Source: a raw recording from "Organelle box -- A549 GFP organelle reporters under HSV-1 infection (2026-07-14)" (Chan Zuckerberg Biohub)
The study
Live A549 human lung adenocarcinoma cells, each well carrying one GFP-tagged organelle marker, are filmed uninfected or with mCherry-tagged herpes simplex virus 1 (HSV-1) at MOI 3, on a spinning-disk confocal.

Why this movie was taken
It is one of 32 infected fields with this marker (wells C3, D3); 18 uninfected fields (A3, B3) are controls. It was not chosen for what it shows. Well C3, virus added. Top left: GFP, labelled ATG101 (autophagosome formation sites); the name is doubtful, since the pattern matches EDC4 (P-bodies) on other plates and two lines may have been swapped. Top right: label-free phase, one plane. Bottom left: viral mCherry, which fills infected cells, one plane. Bottom right: Hoechst (DNA), one plane. Seven frames, at 0, 3, 6, 9, 12, 15 and 18 h after virus addition; 0.351 µm per pixel. GFP is a maximum projection that may not span the cells' depth. Fluorescence is reduced in size, with gamma 0.7 and fixed contrast; the brightest parts can saturate. Bleaching, drift and focus are uncorrected. Cells can move, divide or detach unseen between frames.

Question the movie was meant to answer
Do the GFP pattern, cell shape, viral mCherry and nuclear DNA stain change over 18 h after HSV-1 is added, and if so when and in which cells?

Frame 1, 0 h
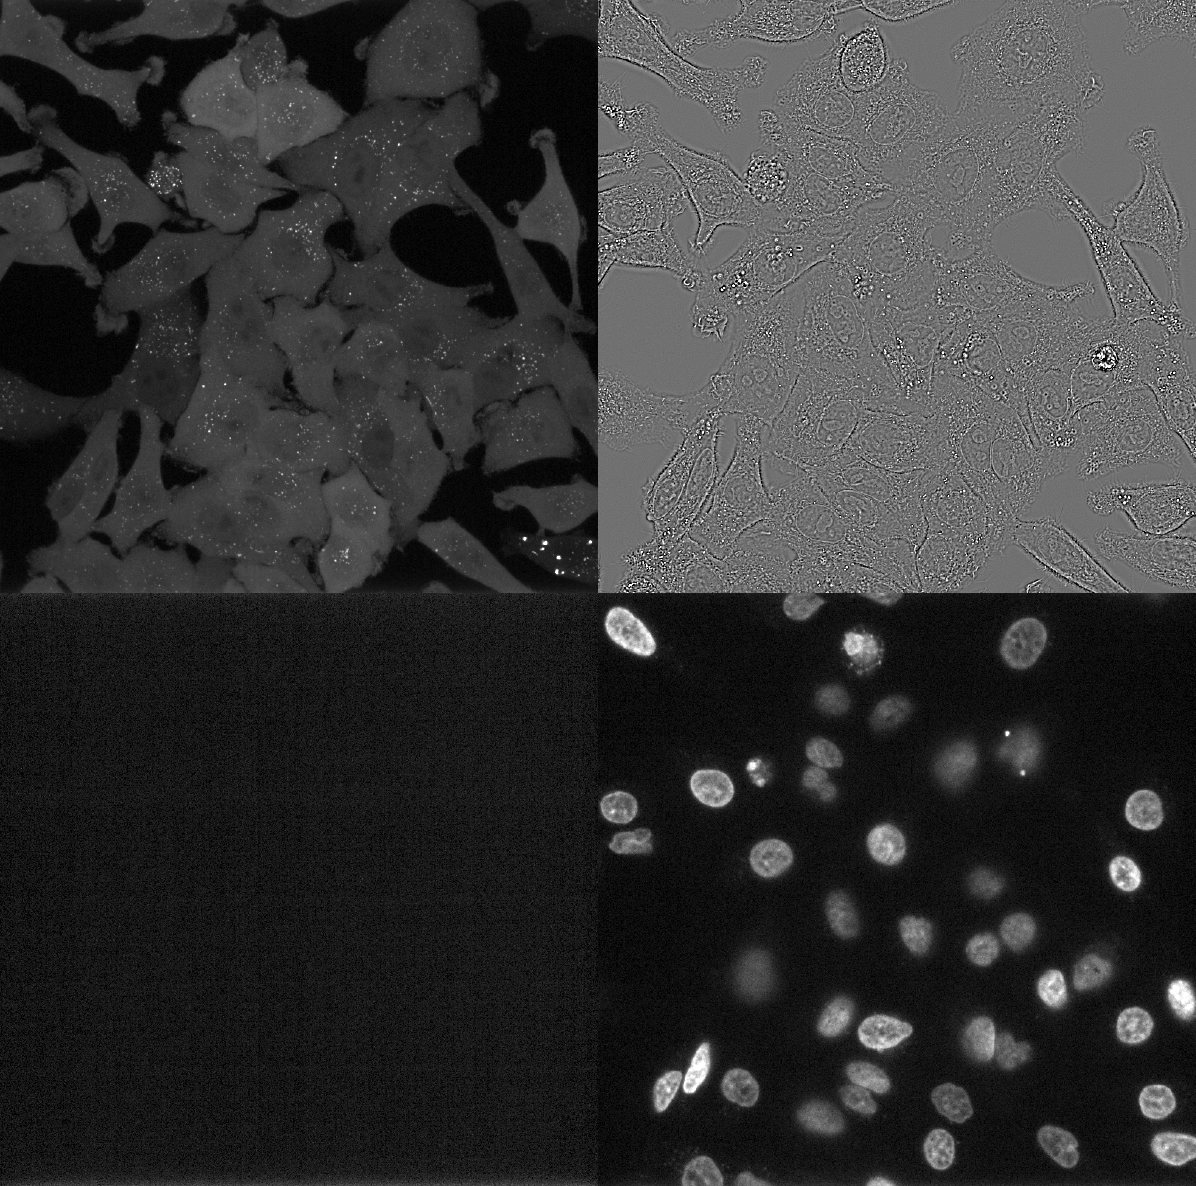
These A549 cells are epithelial-like lung carcinoma cells, and at 0 h they look like a mostly healthy culture in which the virus has not yet expressed detectable genes. Most are flat and spread, packed into a central island with elongated cells at its edges, and the mCherry channel shows only background. That is expected: from other work, HSV-1 must fuse with the cell, send its capsid to a nuclear pore and release its DNA before viral genes are transcribed, so a dark cell may still carry virus.

The tagged protein sits in a diffuse cytoplasmic pool plus scattered small puncta, whose number varies between cells; one cell near the edge instead holds a few large, bright bodies. If the marker is ATG101, puncta would mark sites where autophagosomes start; if EDC4, mRNA-decapping P-bodies. HSV-1 is known to disturb both systems, blocking autophagy through ICP34.5 and degrading mRNA through vhs, so puncta changes alone will not settle the identity.

Most nuclei are smooth ovals with textured chromatin and dark areas that are probably nucleoli. At least two rounded, granular cells already have clumped DNA or small Hoechst-bright fragments, so they were probably damaged before infection could act; one frame cannot tell whether they are dying. The test is whether puncta, shape and chromatin change as mCherry appears.

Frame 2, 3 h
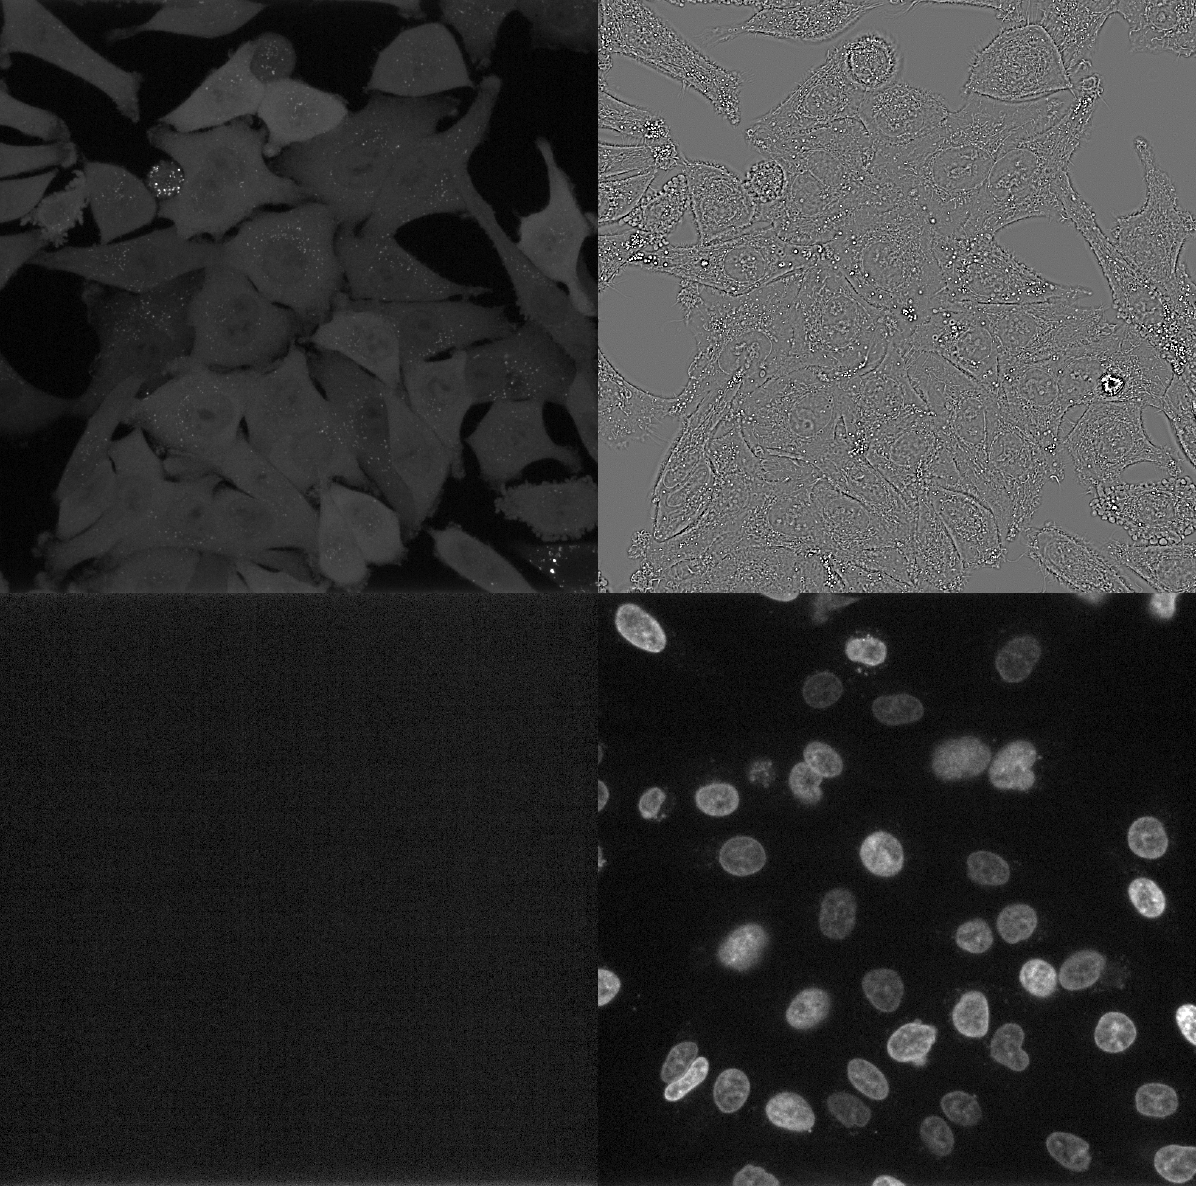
The cells are losing most of their bright GFP puncta before any of them makes detectable viral mCherry, but this early loss is probably not caused by the virus. Across the island, the density of bright foci falls by more than half while most of the diffuse cytoplasmic pool persists. Uninfected wells do much the same over these 3 h: the loss is about half or more in three of four control fields and slower in the fourth.

The shared decline suggests that handling, fresh medium or first exposure raised puncta at 0 h and that they are now relaxing, whether they are P-bodies or autophagosome sites. Incoming tegument vhs, which acts without new viral gene expression, could add to it if the marker is EDC4, but the loss does not require it. A rounded granular cell keeps bright puncta, and the cell with large bodies still holds a few, so the response varies between cells.

The island still covers as much area as at 0 h. Cells have shifted and changed outline, and at least two, one at each side of the field, have blebbed margins; similar blebbed cells occur without virus. Most nuclei remain intact with textured chromatin; their sharper appearance mainly reflects focus. Nothing yet indicates viral replication compartments.

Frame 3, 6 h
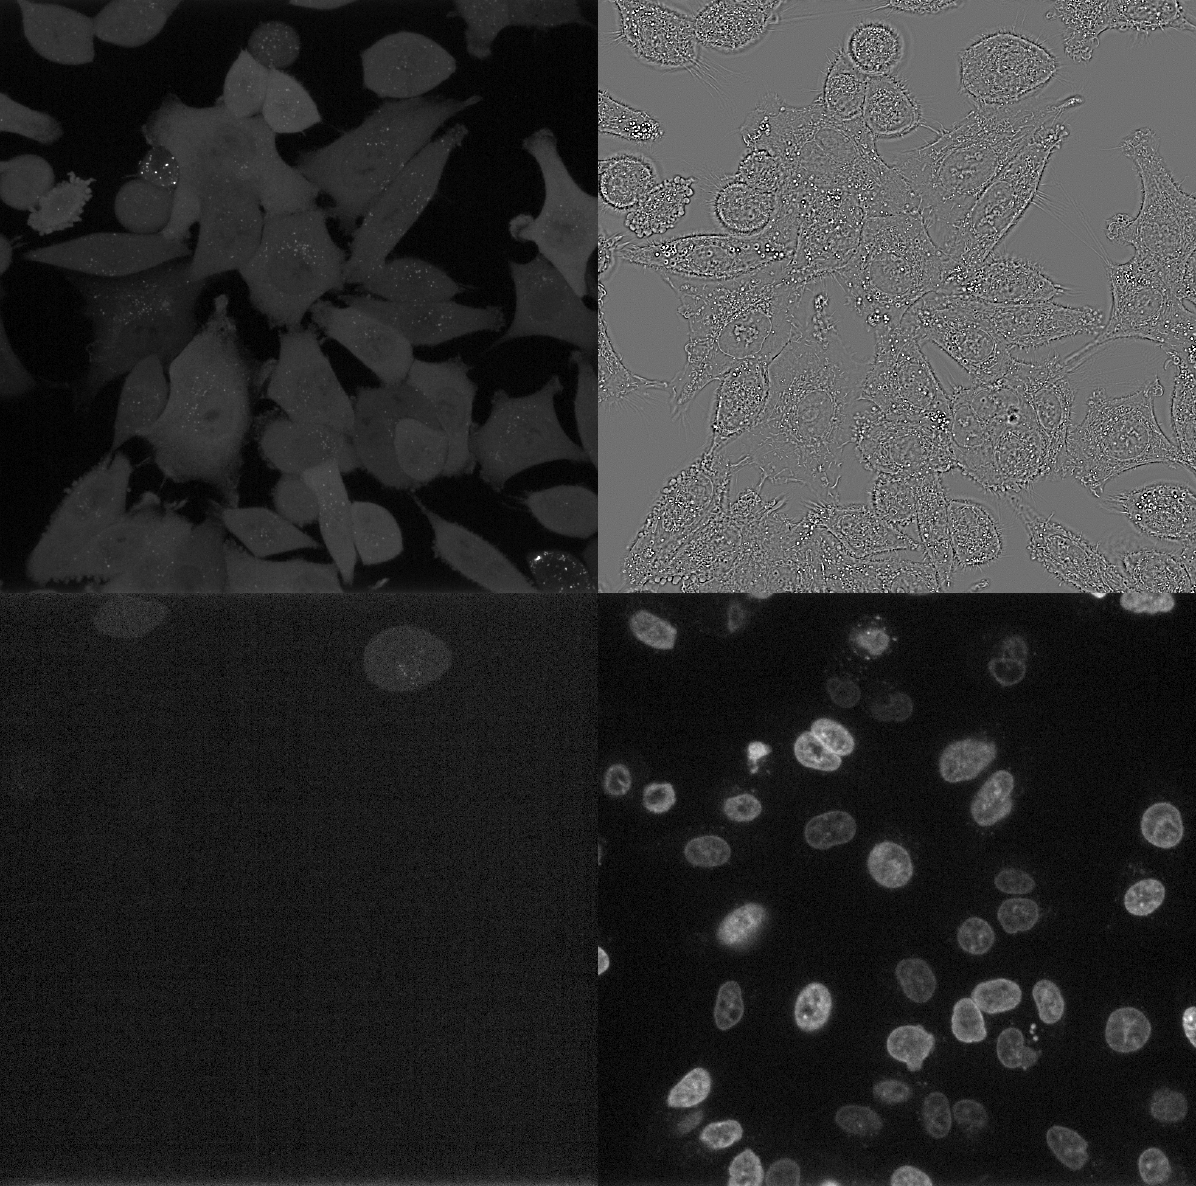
Viral gene expression has now become detectable in a few cells. Two cells at the upper edge make mCherry, the brighter one also with small specks, and two rounded cells on the left are barely above background. Uneven virus dose and entry timing probably explain the stagger.

The brighter cell, already contracted at 3 h, keeps a compact outline with fine retraction fibres, and its nucleus, evenly textured at 3 h, now has Hoechst-poor areas ringed by a thin rim. The faint cell at the left margin has a similar ring. This fits HSV-1 replication compartments pushing host chromatin to the nuclear edge, although one plane and no viral DNA marker leave that unproven.

Shape change is broader than mCherry: many dark cells have shrunk or rounded, opening gaps across the island, so the cells cover about a fifth less area than at 3 h. Uninfected cells spread and gain area over the same hours, so culture stress alone is an unlikely cause; infection probably makes cells contract before the reporter is detectable.

The mCherry-positive cells have smooth GFP with few puncta, while a large central cell retains a perinuclear cluster and the large-body cell keeps its foci. Puncta loss is therefore uneven between cells.

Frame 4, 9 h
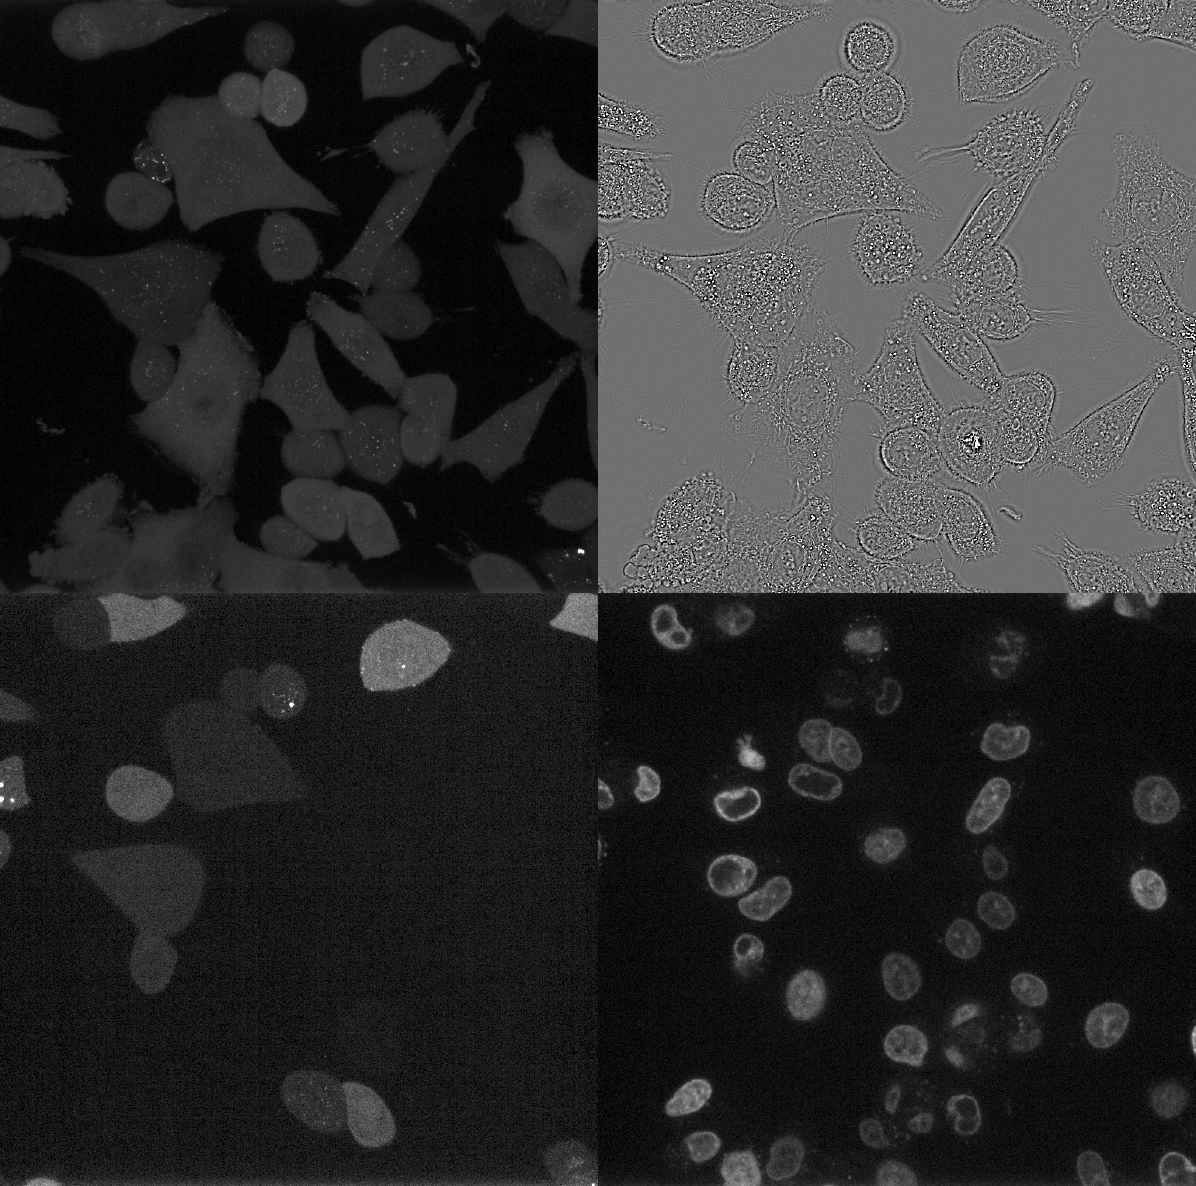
Infection is now advancing across the culture: about seventeen cells make viral mCherry, the faintest barely above background, up from two clear ones, and the first bright cell has brightened strongly. The wide range of brightness fits staggered entry and gene expression.

Many positive cells, including the rounded cell on the left and one of the lower pair, now have Hoechst confined to a rim around dark interiors. The first bright cell's DNA looks clumped. This strengthens the case for replication compartments displacing chromatin; in other infected cells the two happen together, between about 6 and 11.5 h (PMC6832731).

The island is breaking up as cells retract and round, some while still mCherry-dark, including the central cell with perinuclear puncta. Other cells seem to merge. On the left, two cells with unequal GFP at 6 h now share one triangular outline, even GFP and mCherry, and two nuclei. Above it, the two-nucleus polygonal cell and a neighbour distinct at 6 h now form one even cell with three nuclei, only one of them rimmed. Fusion is likely in both, though overlap is not excluded.

Puncta do not track mCherry simply: the lower pair is smooth, but the triangular cell and first bright cell retain foci, weakening the 6 h link between expression and puncta loss.

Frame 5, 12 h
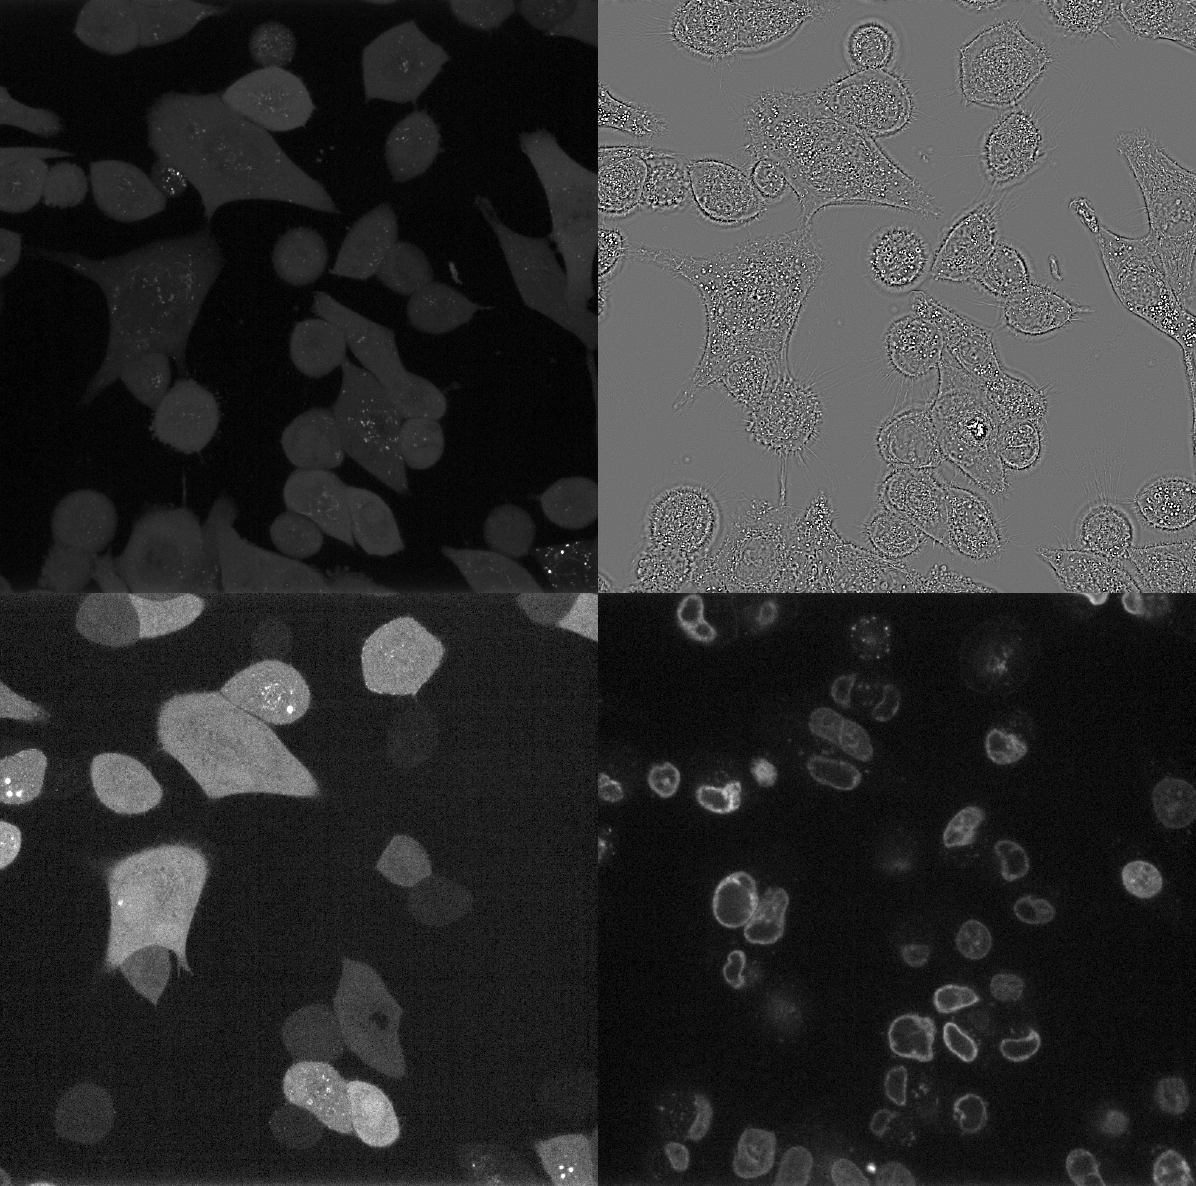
Viral gene expression is accelerating: the large polygonal cell and the left triangular cell have gone from barely positive to bright, and several central cells have newly begun making mCherry. This probably reflects late-starting infections catching up.

Marginated Hoechst is now common, including in the triangular cell's nuclei and the central cluster. A small rounded cell there has a crescent of DNA while mCherry remains undetectable, so nuclear remodelling may precede visible reporter, or the cell may be stressed.

Two adjoining rounded cells near the top, unequally bright at 9 h, now share one outline, even mCherry and two nuclei, suggesting fusion, probably through viral glycoproteins. The triangular cell and the small cell beneath it keep different brightness, arguing against mixing there.

A rounded cell in the lower central group, only just positive at 9 h, has re-spread as its mCherry rises, so rounding can reverse; the central cell that rounded by 9 h stays round and dark. GFP structures are more conspicuous in the re-spread cell, as coarse foci, and in the triangular cell and one of the lower pair, where fine threads and clusters gather near the nuclei. Threads are unlike ordinary round P-bodies, so the protein may be joining or collecting on membranes as infection advances; this is a guess.

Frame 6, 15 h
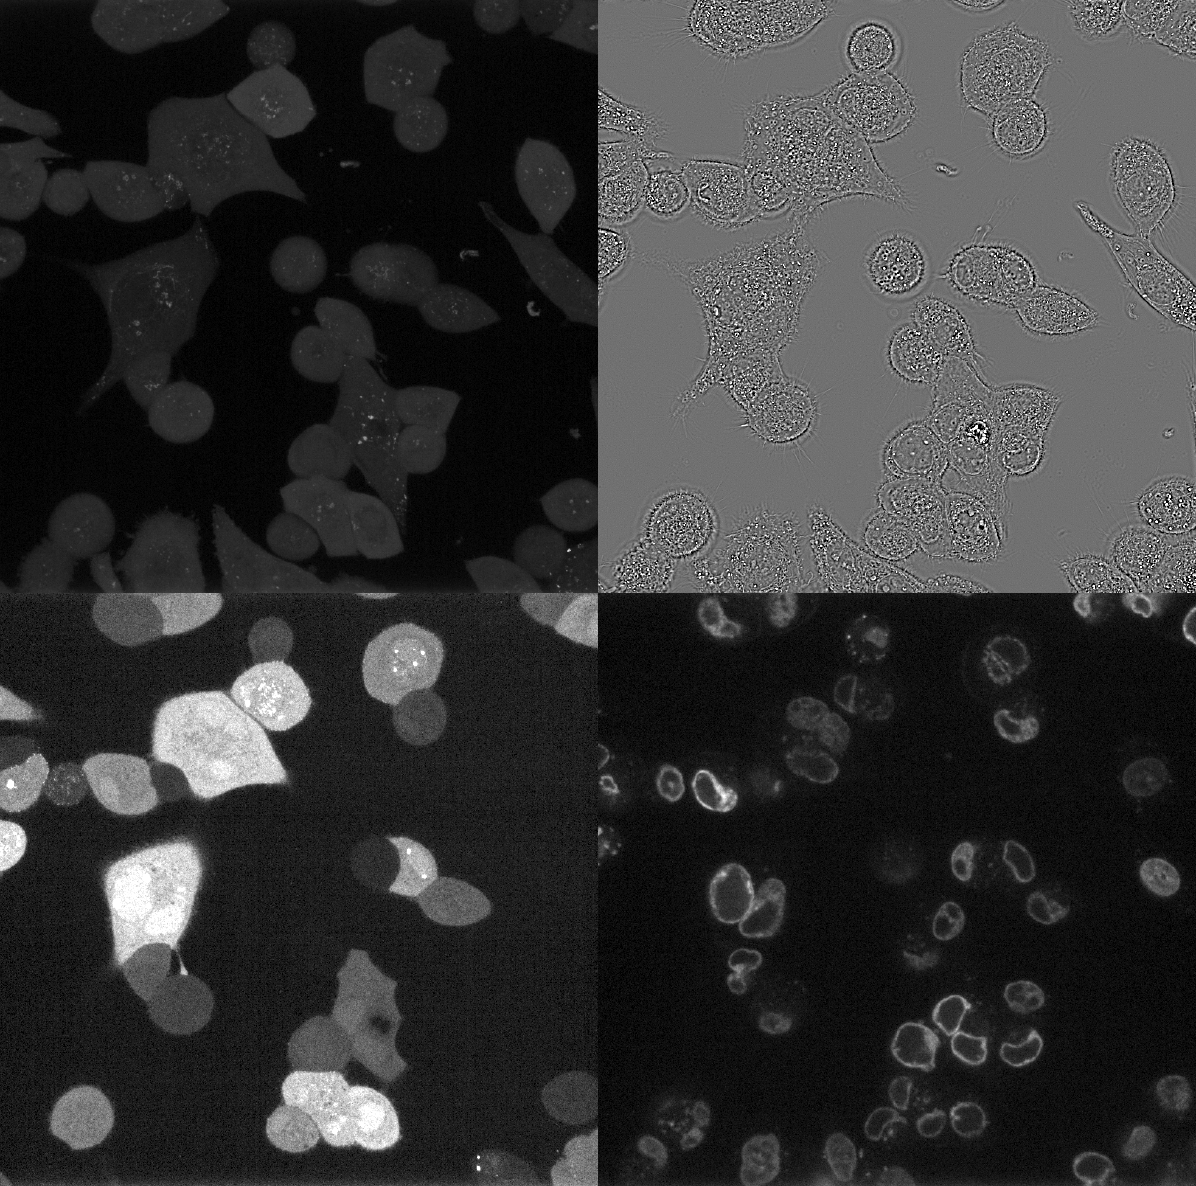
Infected cells are entering a phase of heavy viral protein accumulation, while neighbours that lag begin expressing. The triangular cell's mCherry has about doubled and now concentrates over its two swollen, Hoechst-rimmed nuclei, so reporter fills the space from which host chromatin has withdrawn. The large polygonal cell and its left neighbour show weaker nuclear enrichment. Free reporter could build up there because replication has enlarged the nucleus and cytoplasmic organelles exclude it; a fused viral protein could be imported. The upper polygonal cell, the first to express, has stopped brightening but gains bright specks over a nucleus whose DNA is now patchy, possibly viral assemblies, though the reporter's form is unknown.

Several rounded cells newly show weak mCherry, yet an isolated rounded cell and the elongated right-hand cells remain dark. So does the small central cell with the DNA crescent, 3 h after the crescent appeared, and a neighbour above it also has rimmed DNA without mCherry: chromatin change and reporter are not tightly coupled. Two central cells share one smooth outline but keep a sharp mCherry boundary, so close packing can mimic fusion.

Puncta remain clustered around the nuclei of the triangular and large polygonal cells, even at high viral expression; neither candidate marker is simply dispersed by infection.

